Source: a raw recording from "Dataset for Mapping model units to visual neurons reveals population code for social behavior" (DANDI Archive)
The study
The authors ask how the types of lobula columnar (LC) visual neuron, which carry signals from the fruit fly's optic lobe to the central brain, are involved when a male sees a female and courts her. They combine silencing of LC types, a neural network model and calcium imaging of five types (LC6, LC11, LC12, LC15, LC17).

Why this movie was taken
It is one of many recordings collected to measure LC responses to visual stimuli. A head-fixed male (4-7 days old) on an air-supported ball faced a screen on his right showing moving spots or an animated female that changed size, position and rotation. Filmed is one optic glomerulus in the right hemisphere, the massed axon terminals of one LC type (not named), with GCaMP6f (brighter when calcium rises). Single-plane two-photon imaging; left, fluorescence; right, smoothed rise above each pixel's 25th percentile in this clip. 200 frames over 0-59.7 s of clip time, about 0.3 s apart, each averaging 15 raw frames. Sideways motion was corrected; movement in depth and bleaching were not. Stimulus times and scale are not recorded; the excerpt was not chosen for its content.

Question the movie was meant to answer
Does calcium in these terminals change during the visual session, and if so when and where?

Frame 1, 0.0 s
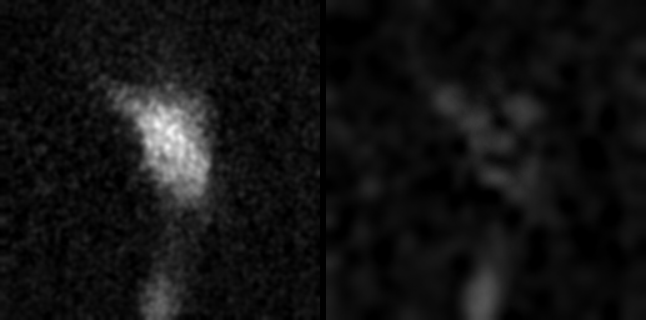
The neurons here are one type of lobula columnar cell, a population whose dendrites each sample a small patch of the visual world in the lobula and whose axons converge into a single optic glomerulus. When a preferred visual feature crosses the dendritic fields, the cells depolarise, voltage-gated calcium channels open in their terminals, and transmitter (probably acetylcholine in LC6, PMC7744102) reaches central-brain neurons that help steer behaviour, including courtship. GCaMP6f therefore reports the input to release. Because many axons intermingle here and retinotopy was not detected in most glomeruli (PMC5293491), the summed signal should say more about what the male sees than where. The experiment asks whether spots or a moving, resizing fictive female drive that signal.

At this moment the terminals are near their resting level. The packed arbor forms a dense body with a tapered tip, bright with resting GCaMP, but the rise above baseline is weak and patchy along it, barely clearing the noise. A separate labelled patch beyond the glomerulus's blunt end, opposite the tip and joined to it by a faint strand, is slightly more elevated; it is probably the axon bundle or a neighbouring neurite of labelled cells. A single frame cannot separate weak activity there from slight movement in depth or later bleaching.

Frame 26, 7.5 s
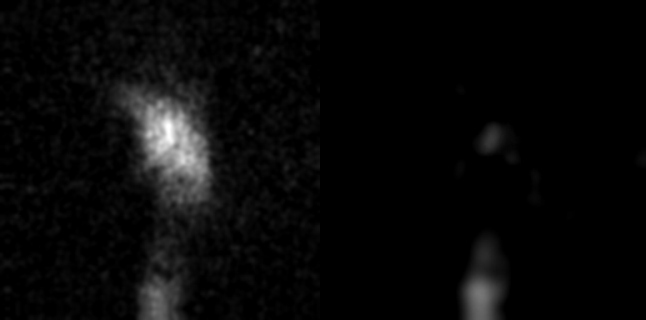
The brain is moving, probably in depth as well as sideways, and these terminals show no clear visually driven calcium rise. The signal alternates between two patterns: at 0.6-2.7 s and again at 4.8-6.9 s the tapered tip, upper margin and lower end of the glomerulus are elevated while the separate neurite patch is weak; at 3.0-4.2 s and 7.5 s those edges fall back and the patch brightens, with its strand filling in. The labelled outline changes too, the tip and upper margin reaching further in the first pattern and shrinking in the second. The sideways displacement of the tissue reverses with each switch.

A stimulus recruiting many LC axons should raise GCaMP6f through the packed core as well, yet the core changes little, with only a small spot at 7.5 s. Opposite changes at the edges and patch fit different neurites entering the imaging plane, perhaps as the fly moves. From 7.2 s the background outside labelled neurites also falls, so part of the dimming at 7.5 s is not calcium leaving the axons. Weak local activity beneath this remains possible.

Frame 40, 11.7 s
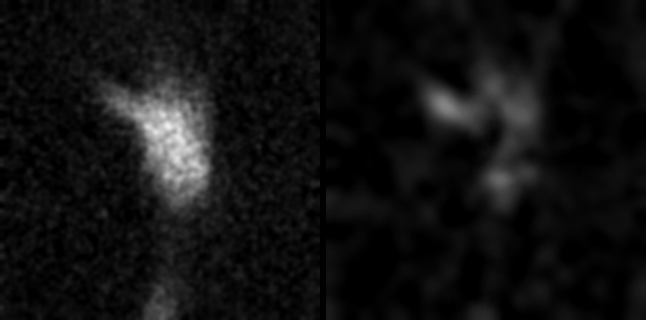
The brain probably stays on the patch-dominant side from 7.5 to 11.4 s and then snaps back to the other, with still no clear population-wide calcium response in these LC terminals. Throughout the hold, the separate neurite patch and its strand stay elevated while the lower core sits at or below baseline. Between 11.4 and 11.7 s, within one frame, the patch loses most of its rise, the tapered tip lengthens, and the tip, upper margin and lower end rise together as the tissue jumps sideways.

GCaMP6f can decay quickly, so speed alone does not exclude some real calcium fall in the patch. However, the return of the same paired pattern, with the arbor's outline changing and the brain displaced at the same moment, favours tissue moving through the plane, perhaps as the fly shifts its body. Separately, background outside labelled neurites sinks to zero by 8.4 s and recovers abruptly between 8.7 and 9.3 s. Everything dims with it, so this is probably a drop in stray light or detector offset, and weak calcium rises during it could be hidden.

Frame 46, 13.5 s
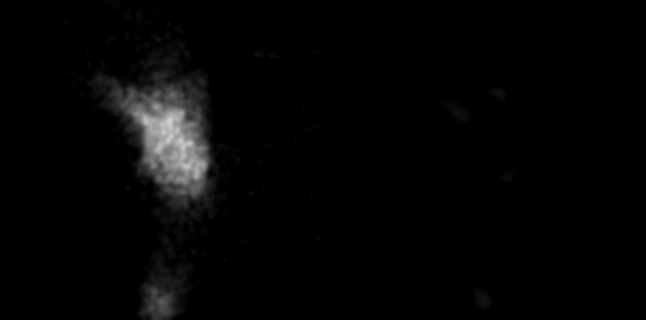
These LC terminals still show no clear population calcium response, and the sudden loss of apparent signal by 13.5 s is probably not calcium leaving the axons. Between 12.9 and 13.2 s the background outside the labelled neurites collapses, and by 13.5 s the rise above baseline has vanished in the tip, margins, lower end and separate patch together. The glomerulus itself stays bright, with its tip and patch still visible. Calcium clearance would dim only GCaMP-containing neurites, so a drop in stray light or detector offset fits better, like the one at 7.2-9.0 s. The visual display could be the source, since similar brief drops occur in recordings from other flies in this series, but with no stimulus times that is a guess. While the background is this low, weak real calcium rises could be hidden.

Before this, from 12.3 to 12.9 s, the patch recovers while the tip and margins stay weakly elevated. A strict alternation between two depths is therefore too simple: an intermediate depth, or weak independent activity in the patch, could explain the overlap.

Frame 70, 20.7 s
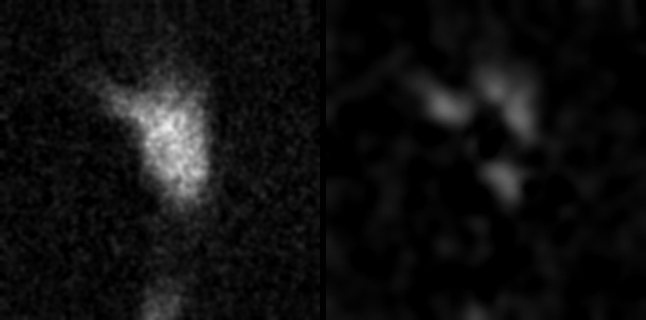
The brain probably moves through another full depth cycle, and these LC terminals still show no calcium rise across the population. The tip, upper margin and lower end are weakly elevated at 14.7 s and stand out at 15.0 s. From 15.3 s the neurite patch brightens, and it peaks with its strand around 17.1 s. It stays high to 20.4 s while the tip retracts and the lower core drops out of the rise map. Then, within one 0.3 s frame, the patch fades and the tip, margins and lower end return by 20.7 s.

A small spot in the upper core rises with the patch, as at 7.5 s, and faint puncta well outside the glomerulus appear at 17.1-19.5 s, then vanish. Structures so far apart changing together, while the core's brightness redistributes, fit a different tissue slice better than visual drive. Activity in a subset of axons remains possible.

The background returned between 14.7 and 15.3 s. Because the tip-and-margin pattern appears both with and without it, the offset and the depth shifts are probably separate.

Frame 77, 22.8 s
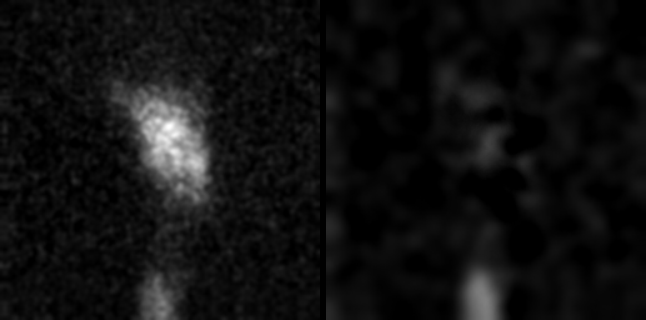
These LC terminals are probably sinking or rising through the imaging plane again rather than answering a visual stimulus. The tip, upper margin and lower end stay elevated to about 21.9 s, then fade over roughly 0.9 s. Meanwhile the neurite patch, faintly visible from 21.3 s, strengthens from 22.2 s and is the brightest rise by 22.8 s. In raw fluorescence the tip shortens and the upper margin thins, while the core stays bright, so the population has not lost its calcium.

This handover is slower than the single-frame snaps at 11.7 and 20.7 s and passes through a state at 22.2 s where edges and patch are both weakly elevated. That supports the intermediate depth suggested earlier. A weak core spot and a faint punctum far from the glomerulus accompany the patch at 22.8 s, as in the previous cycle, again fitting a different tissue slice. Real calcium entry in the patch's neurites could still add to its rise; this single-plane recording cannot separate the two.

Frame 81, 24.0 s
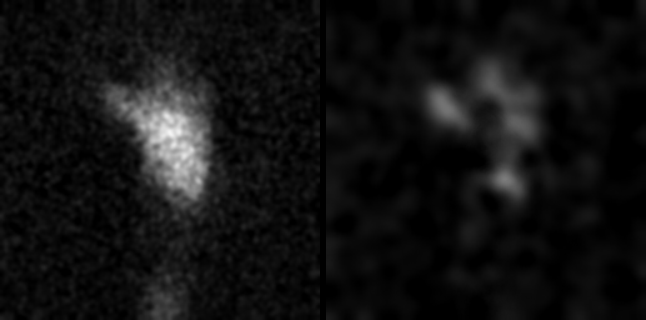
The brain is probably drifting back toward the other depth, and these LC terminals still show no calcium rise shared by the whole population. The neurite patch starts losing signal by 23.1 s, before the edges recover. At 23.4 s the patch, tip and margins are all only weakly elevated. The tip then rises sharply at 23.7 s, and by 24.0 s the tip, upper margin, margin opposite the tip and lower end stand out together while the patch is near baseline. In raw fluorescence the tip lengthens and a diffuse fringe returns along the upper margin, but the core changes little.

This retraces the 21.6-22.8 s handover in reverse, through a similar mixed state, as expected of tissue moving continuously through the plane. The patch-dominant phase was much briefer than the earlier holds, so the movement is irregular, perhaps following the fly's behaviour. The patch's gradual fade could also include real calcium clearance, and local entry in the tip's axons remains possible.

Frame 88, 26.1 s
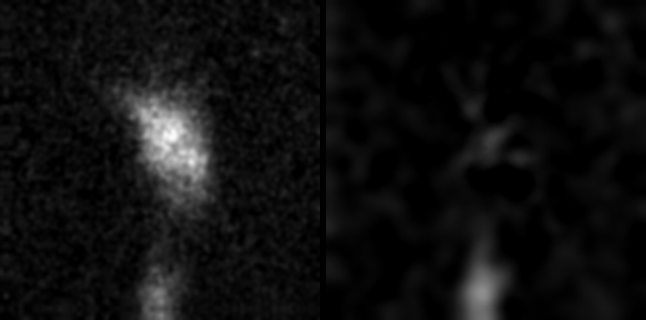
The brain probably reaches the far end of one depth excursion and swings back, and these LC terminals still show no calcium rise across the population. The tip, upper margin and lower end climb together to a peak around 24.3-24.6 s, remain raised at 25.2 s, then collapse to a faint mixed state by 25.5 s as the neurite patch begins to recover. By 26.1 s the patch and its strand dominate, the tip has retracted, and the lower core has dropped out of the rise map.

The core now gives extra support for movement. Its upper part drops out of the rise map at 24.6 s, when the edges are high, and carries a weak streak at 26.1 s, when the patch is high. Visual drive to intermingled axons should not readily trade signal between regions this way, whereas a changing tissue slice would. The fall at the edges is within GCaMP6f's decay speed, so a small calcium contribution there, or entry in the patch's neurites, cannot be excluded.

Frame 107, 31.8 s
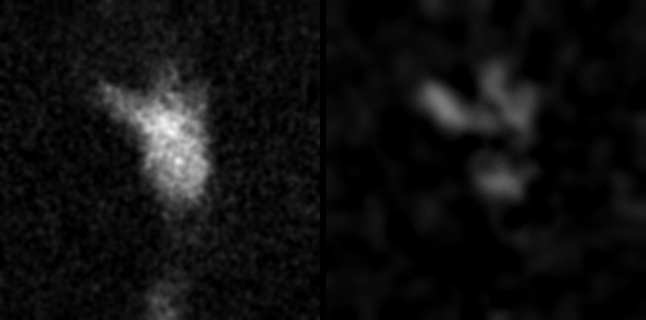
The brain probably stays at the patch-dominant depth for about 5 s, the longest hold so far, and then returns to the other depth, with no calcium rise shared by these LC terminals. From 26.1 to 30.9 s the neurite patch and its strand stay elevated with little decline, while the lower core sits at or below baseline and only weak streaks persist in the upper core and along one side. Between 30.9 and 31.8 s the patch falls to near baseline and the tip, upper margin and lower glomerulus rise together, the tip lengthening in raw fluorescence.

Faint puncta far from the glomerulus, clearest at 30.0 s, appear during the hold and are gone by 31.8 s, as in earlier cycles. That again favours a different tissue slice. Sustained firing in the patch's neurites could also hold calcium up, but would not explain the reshaped arbor. The rise at 31.8 s skips much of the middle core, unlike the broad recruitment expected of intermingled axons.

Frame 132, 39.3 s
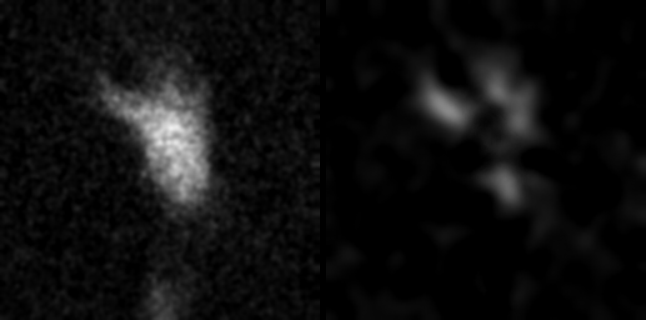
The brain probably stays near the edge-dominant depth for most of these 7.5 s but repeatedly slips toward the other one, and the LC terminals again show no calcium rise shared across the population. The tip, upper margin, margin opposite the tip and lower end are mostly raised, strongest around 36.0-36.6 and 38.1-39.0 s, while the neurite patch then sits near baseline. Three times the pattern lapses: at 32.4-33.0 s, when the tip weakens, the patch recovers and by 33.0 s a streak crosses the middle core; at 35.1 s; and at 37.2-37.5 s. Each resembles the earlier mixed states, so each is probably a partial shift in depth.

From 34.2 to 38.1 s, parts of the core fall to baseline or below, then at 39.3 s the upper core partly refills. The edges weaken and recover just as the patch does the opposite, which movement explains simply. Repeated bursts confined to edge axons, with the core low, are unlikely among intermingled axons, though local activity in the tip cannot be excluded.

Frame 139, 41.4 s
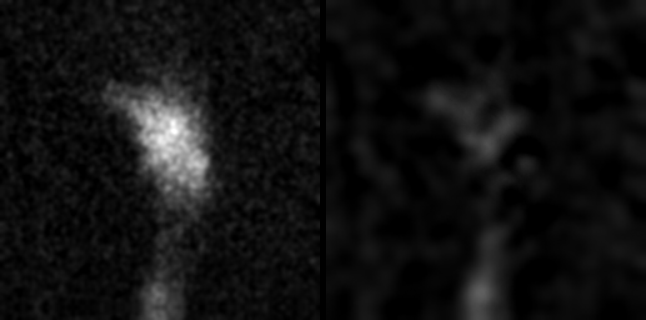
The brain probably leaves the edge-dominant depth and drifts slowly toward the other one, and these LC terminals still show no calcium rise shared across the population. The tip, upper margin and lower end hold to 39.6 s, then fade between 39.9 and 40.2 s as the neurite patch begins to recover. The shift then stalls for about a second: at 40.8 s the tip partly rebounds and a streak crosses the middle core, as in the mixed state at 33.0 s. By 41.4 s the patch and its strand carry the strongest rise, while the tip is faint and shorter in raw fluorescence.

The core stays bright throughout, so the fading edges do not reflect a population-wide fall in calcium. The core streak changes shape between frames, which fits a moving tissue slice, although brief activity in a few axons is possible. A faint rise outside labelled neurites from 39.9 s suggests a small background offset, so the weakest core signals should not be read as calcium.

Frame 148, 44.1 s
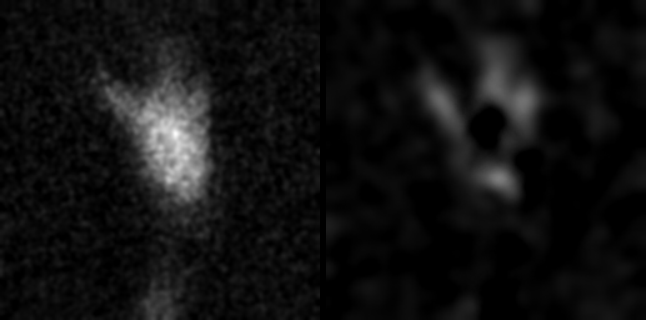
The brain probably holds the patch-dominant depth for about 2 s and then snaps to the other one, and these LC terminals still show no calcium rise shared across the population. From 42.0 to 43.8 s the neurite patch and strand stay elevated, the tip fades, and the lower core is near or below baseline. A streak in the upper core strengthens to about 43.2 s, and faint puncta appear far from the glomerulus, as in earlier holds.

By 44.1 s, within one 0.3 s frame, the patch drops to near baseline while the tip, upper margin and lower end rise. The spot of upper core that carried the streak falls below baseline, and in raw fluorescence the tip lengthens and the upper fringe returns. So complete a fall is near the limit of GCaMP6f's decay, and its match with a reshaped arbor favours a sudden tissue shift, perhaps a body movement. Some real calcium entry in the edge axons cannot be excluded.

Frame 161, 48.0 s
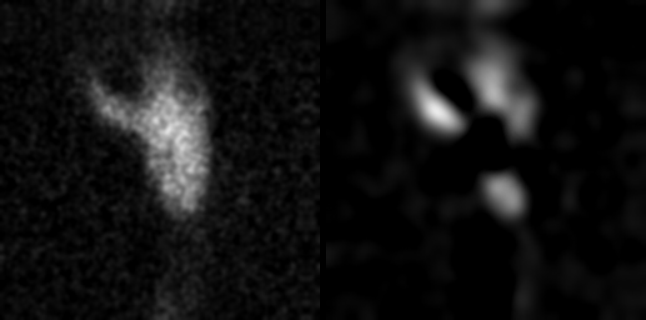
The brain probably moves past the earlier edge-dominant depth, in an uneven rather than steady shift, and these LC terminals still show no calcium rise shared across the population. The tip, upper margin and lower end stay raised throughout but weaken at 45.3 and 46.8 s, then strengthen to 48.0 s, when the tip shows one of the strongest rises so far. Meanwhile much of the middle core falls below baseline, and the neurite patch fades in raw fluorescence.

The arbor is also reshaped. By 48.0 s the tip is a thin, bent arm with a dark gap between it and the upper margin, the body is narrower, and its lower end reaches further. The gap lies below baseline right beside the bright tip, as expected if labelled axons were displaced or a different slice entered the plane; calcium entry alone would brighten the tip in place. Some real activity in the tip's axons could still add to its rise. The depths are therefore better seen as a continuous range than as two states.

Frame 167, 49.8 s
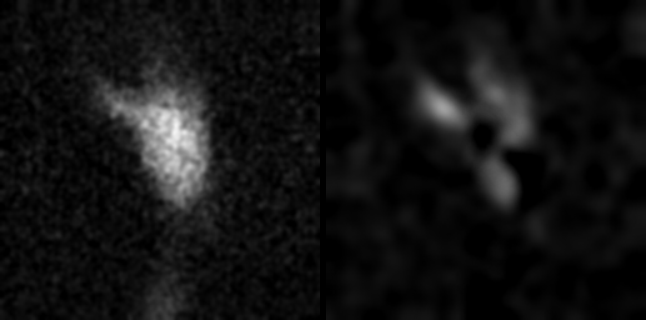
The brain is probably easing back from the extreme depth reached at 48.0-48.3 s, and these LC terminals still show no calcium rise shared across the population. The upper margin peaks at 48.3 s and weakens steadily to 49.8 s, whereas the tip stays strongly raised to 49.2 s and only then dims. Over the same period, the gap between them fills in and the arbor's lower end retracts. The neurite patch reappears in raw fluorescence but only returns to about baseline in the rise map, so the tissue has probably not reached the patch-dominant depth.

The core moves the opposite way from the edges: its large below-baseline zone shrinks to a small spot by 49.8 s, while a new low area opens beside the lower body. Calcium clearance from the edge axons could explain their slow dimming, but not the core's recovery or the reshaped arbor. The brain's sideways displacement shrinks over the same interval, and this stepwise retreat supports the continuous range of depths. A slight background rise from about 49.5 s makes the faintest signals unreliable.

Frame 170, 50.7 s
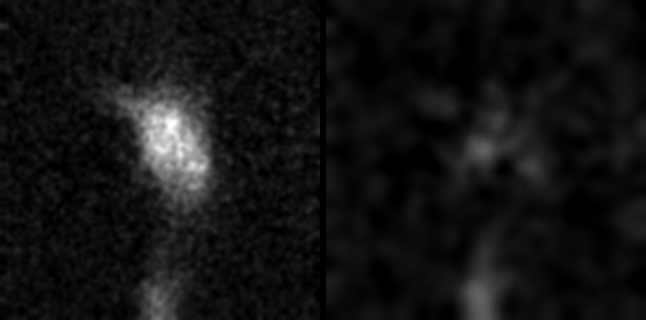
The brain probably completes its retreat from the extreme depth of 48.0 s and reaches the patch-dominant one, and these LC terminals still show no calcium rise shared across the population. The easing was not steady: the tip and upper margin are still clearly raised at 50.1 s, drop sharply by 50.4 s through a mixed state, and are faint by 50.7 s. The neurite patch begins to rise by 50.4 s and is the strongest signal with its strand at 50.7 s, when the tip is also fainter and shorter in raw fluorescence.

Passing from extreme to edge-dominant to mixed to patch-dominant in sequence supports a continuous range of depths. The middle core, below baseline until 50.4 s, carries a small rise at 50.7 s, and its raw fluorescence looks brighter and patchier. Brief calcium entry in a few axons could do this, but a core spot has accompanied the patch in earlier cycles, so a changed tissue slice is likelier.

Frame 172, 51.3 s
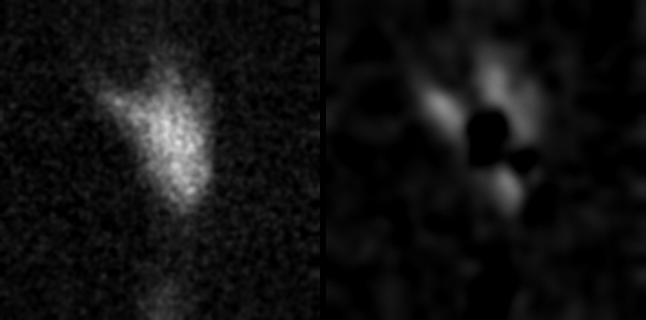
The brain probably snaps from the patch-dominant depth to an edge-dominant one, short of the 48.0 s extreme, and these LC terminals still show no calcium rise shared across the population. The neurite patch holds to 51.0 s, then falls to baseline or below by 51.3 s, within one 0.3 s frame. In that same step the tip, upper margin, margin opposite the tip and lower end rise sharply, while the middle core drops well below baseline. In raw fluorescence the core dims, the lower end extends and a notch opens between tip and upper margin, while the brain jumps sideways about half as far along as at 48.0 s.

Calcium entry could brighten the edges this fast, but would not reshape the arbor or empty the core beside them. No mixed state is caught, unlike the slow approach before 50.7 s, so a sudden body movement is a likely cause. The core spot weakens at 51.0 s while the patch holds, so the two are not tightly linked; slight movement or brief activity in a few axons could explain it.

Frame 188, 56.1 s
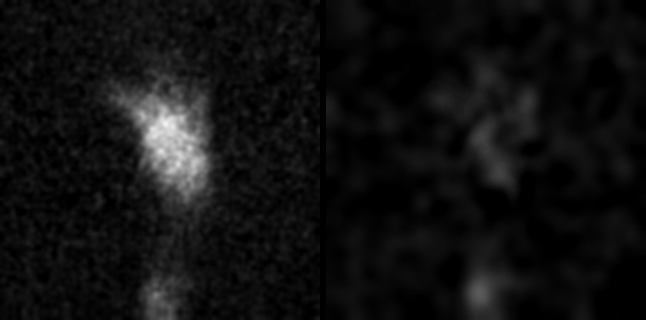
The brain probably swings out and back twice, first almost to the 48.0 s extreme, and these LC terminals still show no calcium rise shared across the population. From 51.3 s the tip, upper margin and lower end climb unevenly, easing at 51.9 s, to a strong rise at 52.8 s, close to but not beyond that of 48.0-49.2 s. The low zone in the middle core widens and the neurite patch almost vanishes. In raw fluorescence the tip is again a bent arm set off by a dark gap, as at 48.0 s.

By 53.7 s the patch has returned and a weak streak links tip to lower end, a mixed state that lasts to 54.3 s. The edges rise again at 54.6 s and peak at 54.9 s, when the tip matches its 52.8 s level, though the margin and lower end do not. They fade by 55.5 s, flicker at 55.8 s, and the patch leads by 56.1 s, when the core is compact and bright in raw fluorescence.

GCaMP6f could follow these rises and falls, so added calcium entry in the tip's axons is possible, but it would not empty the neighbouring core. The swings since 48.0 s are quicker and reach further toward the edge-dominant side, perhaps because the fly is more active, though its behaviour is not recorded here.

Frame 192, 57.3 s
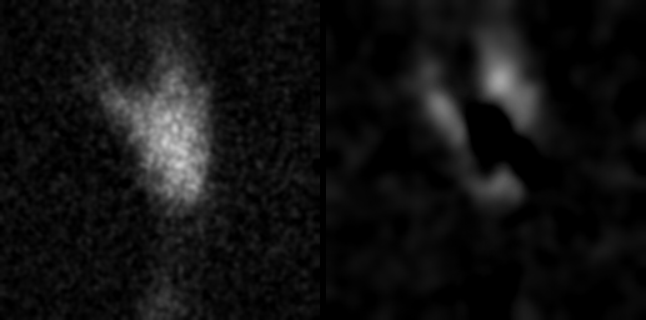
The brain probably holds the patch-dominant depth for about another second, then jerks toward the extreme one, and these LC terminals still show no calcium rise shared across the population. From 56.1 to 57.0 s the neurite patch stays elevated and the core compact and bright. Faint core streaks change position from frame to frame, so they are closer to noise or small tissue shifts than to sustained firing.

Between 57.0 and 57.3 s, the tip, upper margin and lower end rise sharply while the core falls well below baseline and the patch drops to about baseline. In raw fluorescence the core dims, the tip splays away across a notch, and the upper margin extends outward as a broad projection.

This repeats the abrupt 51.3 s transition, again with no intermediate state caught, which favours a sudden body movement. The upper margin now rises more than the tip; added calcium entry there is possible, but would not move the arbor's edges or darken its core.

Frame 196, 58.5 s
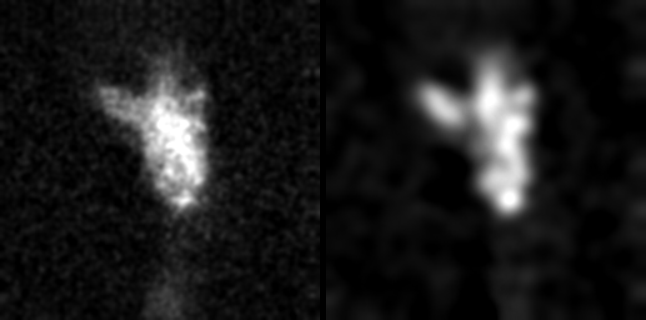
These LC terminals probably now show their first convincing calcium rise shared across much of the population. Between 58.2 and 58.5 s, within one frame, the core goes from well below baseline to strongly elevated, joining the upper margin, tip and lower end. Raw fluorescence climbs through the packed arbor to its brightest so far, about a third above its level at earlier times when the brain was similarly displaced, while tissue outside the labelled neurites stays dark, so stray light is unlikely.

Just before this, the tip and upper margin peak around 57.6-57.9 s and weaken by 58.2 s around an empty core, as in earlier depth excursions. The tip also thickens by 58.5 s, so some movement probably contributes, but the brain shifts little sideways in this step and no earlier depth made core and edges this bright together. Synchronous firing of many LC axons, opening calcium channels in their terminals, fits better and is fast enough for GCaMP6f. The rise is uneven, strongest along the core side opposite the tip and at the lower end. The neurite patch looks near baseline only because it is usually dim at this displacement: it too is roughly 30% brighter than at matched earlier times. A visual stimulus is a plausible trigger, but its timing is unknown.

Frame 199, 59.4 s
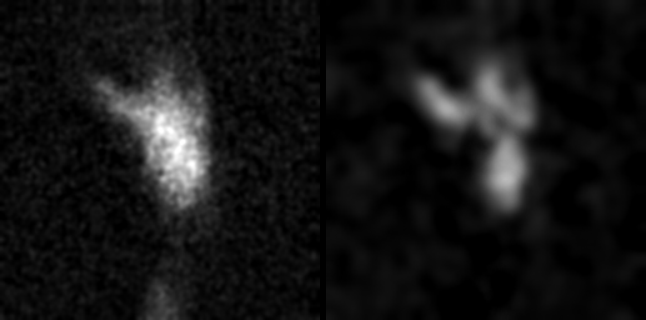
The LC terminals probably reach the peak of their shared calcium rise and then clear it, as expected after a brief burst of firing. From 58.5 to 58.8 s the arbor largely keeps its outline, yet the rise strengthens and spreads through the core from upper margin to lower end. That growth without much reshaping supports calcium entry over a depth shift. By 59.1 s the signal has dropped sharply, most of all in the middle core, and by 59.4 s the glomerulus as a whole is weaker still: its excess over similarly displaced earlier times goes from nearly 40% to about 20% and then 15%. A halving in 0.3-0.6 s fits GCaMP6f's decay once channels close and calcium is pumped out or buffered.

Movement probably adds little to the first fall, because the brain's displacement is steady from 58.8 to 59.1 s, but it may add by 59.4 s, when the tissue starts to drift back. The lower core holds its moderate rise over that last step, so some calcium probably lingers there. The neurite patch is still slightly brighter than expected to 59.1 s and matches its usual level by 59.4 s, so it probably shares weakly in the transient. One transient, without stimulus times, cannot show what triggered it.

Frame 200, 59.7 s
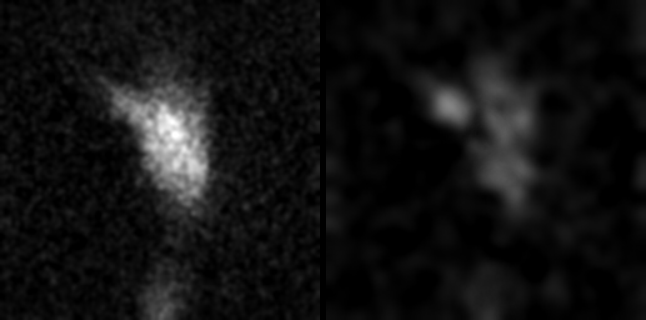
The LC terminals probably finish clearing most of the calcium from their brief shared rise, while the tissue drifts back toward an intermediate depth. Within 0.3 s the upper margin and lower end lose much of their signal. The tip's rise shrinks to a compact spot near its base, and a weak, diffuse rise remains through the core.

Decay of GCaMP6f could explain general dimming, but not the accompanying reshaping: in raw fluorescence the outer tip thins, the lower end retracts slightly, and the neurite patch broadens and rises faintly above baseline, as in earlier mixed states. The core's weak rise may be residual calcium, although mixed depths have shown faint core streaks before.

The clip ends with one probable population-wide calcium transient, around 58.5-58.8 s, against many changes better explained by movement in depth. Without stimulus times or a structural reference channel, neither its trigger nor its true size can be settled.

